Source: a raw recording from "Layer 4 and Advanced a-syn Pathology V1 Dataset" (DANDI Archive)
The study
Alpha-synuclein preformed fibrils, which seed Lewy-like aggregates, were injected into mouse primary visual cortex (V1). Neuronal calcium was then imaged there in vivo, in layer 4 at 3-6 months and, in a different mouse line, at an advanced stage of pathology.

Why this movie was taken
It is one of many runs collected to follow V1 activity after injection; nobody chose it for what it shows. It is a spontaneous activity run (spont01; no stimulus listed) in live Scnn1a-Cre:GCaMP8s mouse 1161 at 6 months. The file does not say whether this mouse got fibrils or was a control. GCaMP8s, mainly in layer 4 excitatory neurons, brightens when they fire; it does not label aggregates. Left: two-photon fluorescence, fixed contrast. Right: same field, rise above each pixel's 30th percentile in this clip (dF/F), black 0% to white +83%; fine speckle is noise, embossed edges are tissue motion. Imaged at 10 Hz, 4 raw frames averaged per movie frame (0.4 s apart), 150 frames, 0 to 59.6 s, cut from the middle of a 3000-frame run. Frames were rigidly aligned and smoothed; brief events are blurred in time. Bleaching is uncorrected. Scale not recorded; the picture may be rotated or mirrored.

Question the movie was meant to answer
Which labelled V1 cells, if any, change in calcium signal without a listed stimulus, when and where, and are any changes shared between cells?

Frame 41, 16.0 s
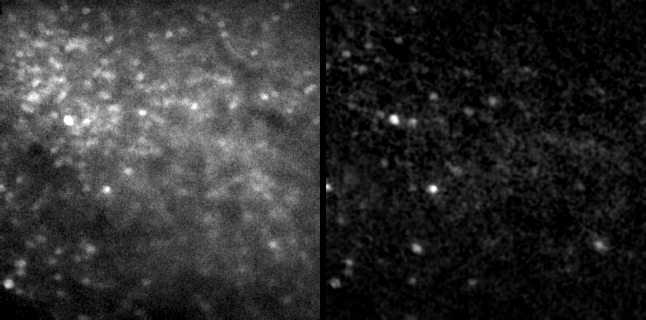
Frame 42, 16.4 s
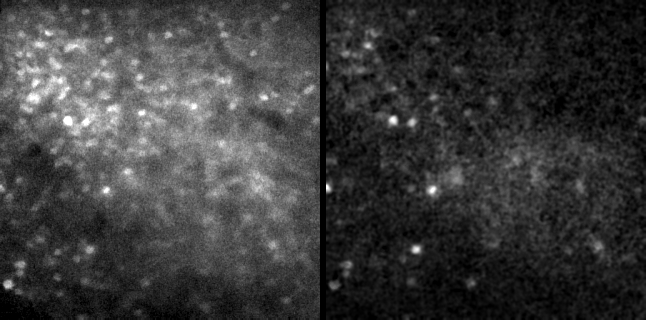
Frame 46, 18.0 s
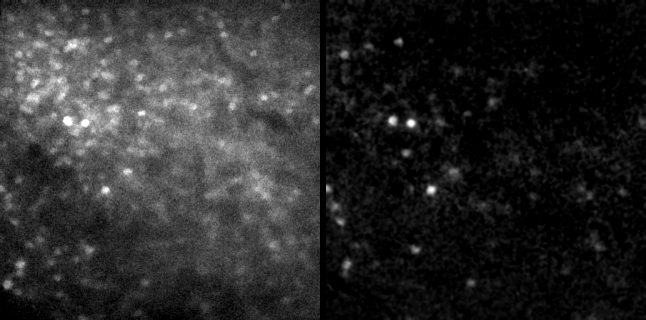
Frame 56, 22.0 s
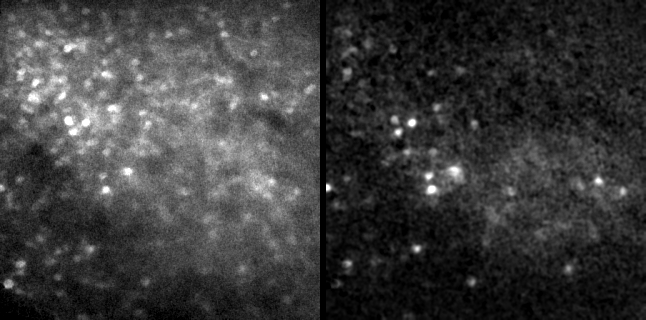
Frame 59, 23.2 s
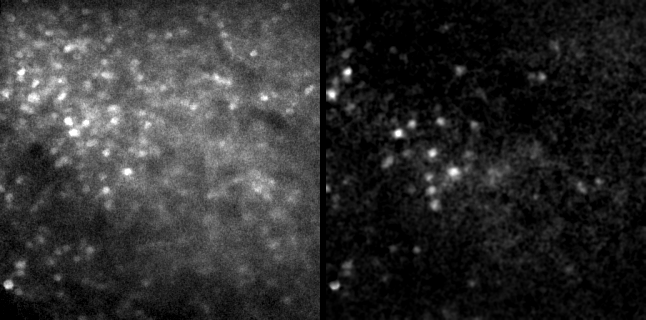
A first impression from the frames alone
A scattered ensemble switches on within a frame or two, stays on for seconds, and returns in much the same membership. Seen: members are on at about 15.6-23 s, mostly quiet from 25 to 46 s, on from 46.4 s, waning by 57.2 s and up again at 58.0 s. The onset is step-like in several members while the decline is gradual and uneven. Inference: fast entry with slow, cell-specific exit suggests a network or arousal state instead of one burst of spikes, because GCaMP8s decays far faster than these elevations. It would be notable in spatially intermixed layer 4 excitatory cells without a listed stimulus, though focus is not excluded.

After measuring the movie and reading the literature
Scattered V1 cells switch on together, twice
In one minute without a listed stimulus, a scattered handful of nerve cells in mouse visual cortex (8 of 209 measured spots passed in both periods) became active together for about 7 seconds, fell silent for over 20 seconds and came on together again; this happened in one of six recordings, its cause was not measured, and it looks like an ordinary state or gaze change rather than something new.

The cause of this event could not be tested: there is no record of eyes, pupil, running or screen, and no depth stack. The rest of the run, which the reader wanted checked, is not available.

The event itself is there. With local background removed, the border cell, edge cell, dim-region cell and the cell far below rise from flat baselines at about 15.6 s, stay up until about 22 s, are flat from about 26 to 46 s and rise again to similar size. The bright dense pair belongs too; one of its cells saturates the left panel and was read from the right.

Eight of 209 ROIs pass in both epochs, of 20 and 12. 'Much the same membership' holds for the strong core, not for every cell. A scan that did not know the epochs chose 16.0 and 46.4 s and beat shifted data (r=0.68, p=0.0025). That is one repeat, in one of six movies.

Entry is fast per cell but staggered: the border cell waits two seconds in the second epoch, and one dim-region cell joins only then, at about 53 s. Exit takes 1.3-3.8 s, differing between cells.

Focus is the serious rival. Member activity correlates at -0.53 with how well inactive anatomy matches its template, and anatomy differs slightly between states. But depth alone cannot make border and edge cells equal at 16.0 s (0.62, 0.67) and 0.09 against 1.49 at 48.0 s, and members stay correlated at 0.72 after that measure and global signal are regressed out. Focus may contribute; it is unlikely to be the main cause.

No other movie (0 of 5) shows a returning set. In a grating run of the same field, at most 4 of 8 members are up together, as chance gives, though their pair correlation (0.18) stays above shifted data. So the coupling is weaker there, not absent. All five other movies show abrupt many-cell changes, but movement is not excluded in them.

A shared drive, such as gaze or arousal, is the likeliest reading. Partial exchange of cells (24 on, 20 off at 46.4 s) hints at gaze, but is lopsided at other switches (33 on, 11 off at 15.2 s). Frame averaging cannot create seven-second plateaus; the 60 s excerpt limits what one return can mean.

Recurring spontaneous ensembles in mouse visual cortex are known (PMC8376248). What is left is one example in a mainly layer 4 line. Fibril status is unrecorded, and no source paper was found.

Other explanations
Focus/axial motion as the main cause (about 7%). FOR: the member mean correlates -0.53 with anatomy match, and PC1 of active cells 0.50, just above its null 95th of 0.49; masked anatomy agrees less between states (0.957-0.970) than within (0.978-0.981), and the two epochs resemble each other (0.968); 92 little-active ROIs co-vary across epochs, r=0.43. AGAINST: one depth variable cannot fit. Border/edge cells are 0.62/0.67 at 16.0 s but 0.09/1.49 at 48.0 s, and (240,83) is about 0 in epoch 1 but 1.09 in epoch 2; member pair r stays 0.72 (from 0.77) after regressing out anatomy match and global signal; contrast of three vessels changes little (0.584-0.591, 0.596-0.612, 0.723-0.752), though one dips in epoch 2; 16 ROIs are higher and 3 lower in both epochs. A minor focus contribution is not excluded; no z-stack exists to settle it.
Lateral motion at the field edge (<2%): state-mean shift <=0.05 px; no edge-fill signature; interior cells share the time course.
Neuropil contamination (<3%): local subtraction leaves the events.
Chance overlap (about 3%): p=0.0025 by scan, one of six movies, one repeat.
Processing: averaging four frames blurs 0.4 s and cannot make 7 s plateaus; the 30th-percentile baseline affects display but the main traces were recomputed from the left panel; per-pixel contrast saturates one dense cell. The 60 s excerpt of a 300 s run could make a single repeat look special and cuts off the second exit.
Fibril effect (<5%, untestable): group not recorded.

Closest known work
Nearest: PMC8376248 (opened in part). L2/3 of awake mouse visual cortex before a static blue screen; spontaneous ensembles recur within and across days, about half stable to days 43-46. Same: recurring spontaneous sets in mouse visual cortex. Differs: layer 2/3, five-minute sessions, ensemble detection. Left as new here: one example in a mainly layer 4 line with seconds-long occupancy and staggered entry.
PMC5030095 (opened in part): running changes L2/3 and L4 V1 cells depending on light; excitatory cells largely unresponsive in darkness. Differs: behaviour recorded, no recurrence analysis.
PMC10506534 (opened in part): saccade-responsive cells in Allen data including a Scnn1a line and grey screen; lower rates in V1 layer 4, and responses look motor rather than visual. This counts somewhat against a saccade account here.
PMC8643497 (opened in part): fibril-injected mice, S1 L2/3; more spontaneous activity, synchrony raised only during whisking.
PMC10060165 (opened in part): jGCaMP8 kinetics; the passages returned give a fly half-decay for jGCaMP8s of about 0.2 s, no mouse number.
Not opened (abstracts only): PMC9534749 (saccade responses in mouse V1); PMC8389421 (multiple discrete states in rat visual cortex ECoG).

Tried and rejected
Masked-anatomy focus test: small state-linked difference, not decisive, so cell-pair dissociation and regression were added. Spatial clustering: pair correlation almost flat with distance (0.064 to 0.049). A second recurring set (0-15 s and 40-46 s): r=0.17, null 95th 0.16, 99th 0.23, not claimed. Abrupt switching as a general neural motif: not claimed, since focus was not excluded in the other movies (PC1 tracks anatomy match at 0.68 in rec_16238961, null 95th 0.70; PC1-3 maximum 0.31 exceeds its null 0.27 in the grating run). A check failed (script error), rerun as a check.

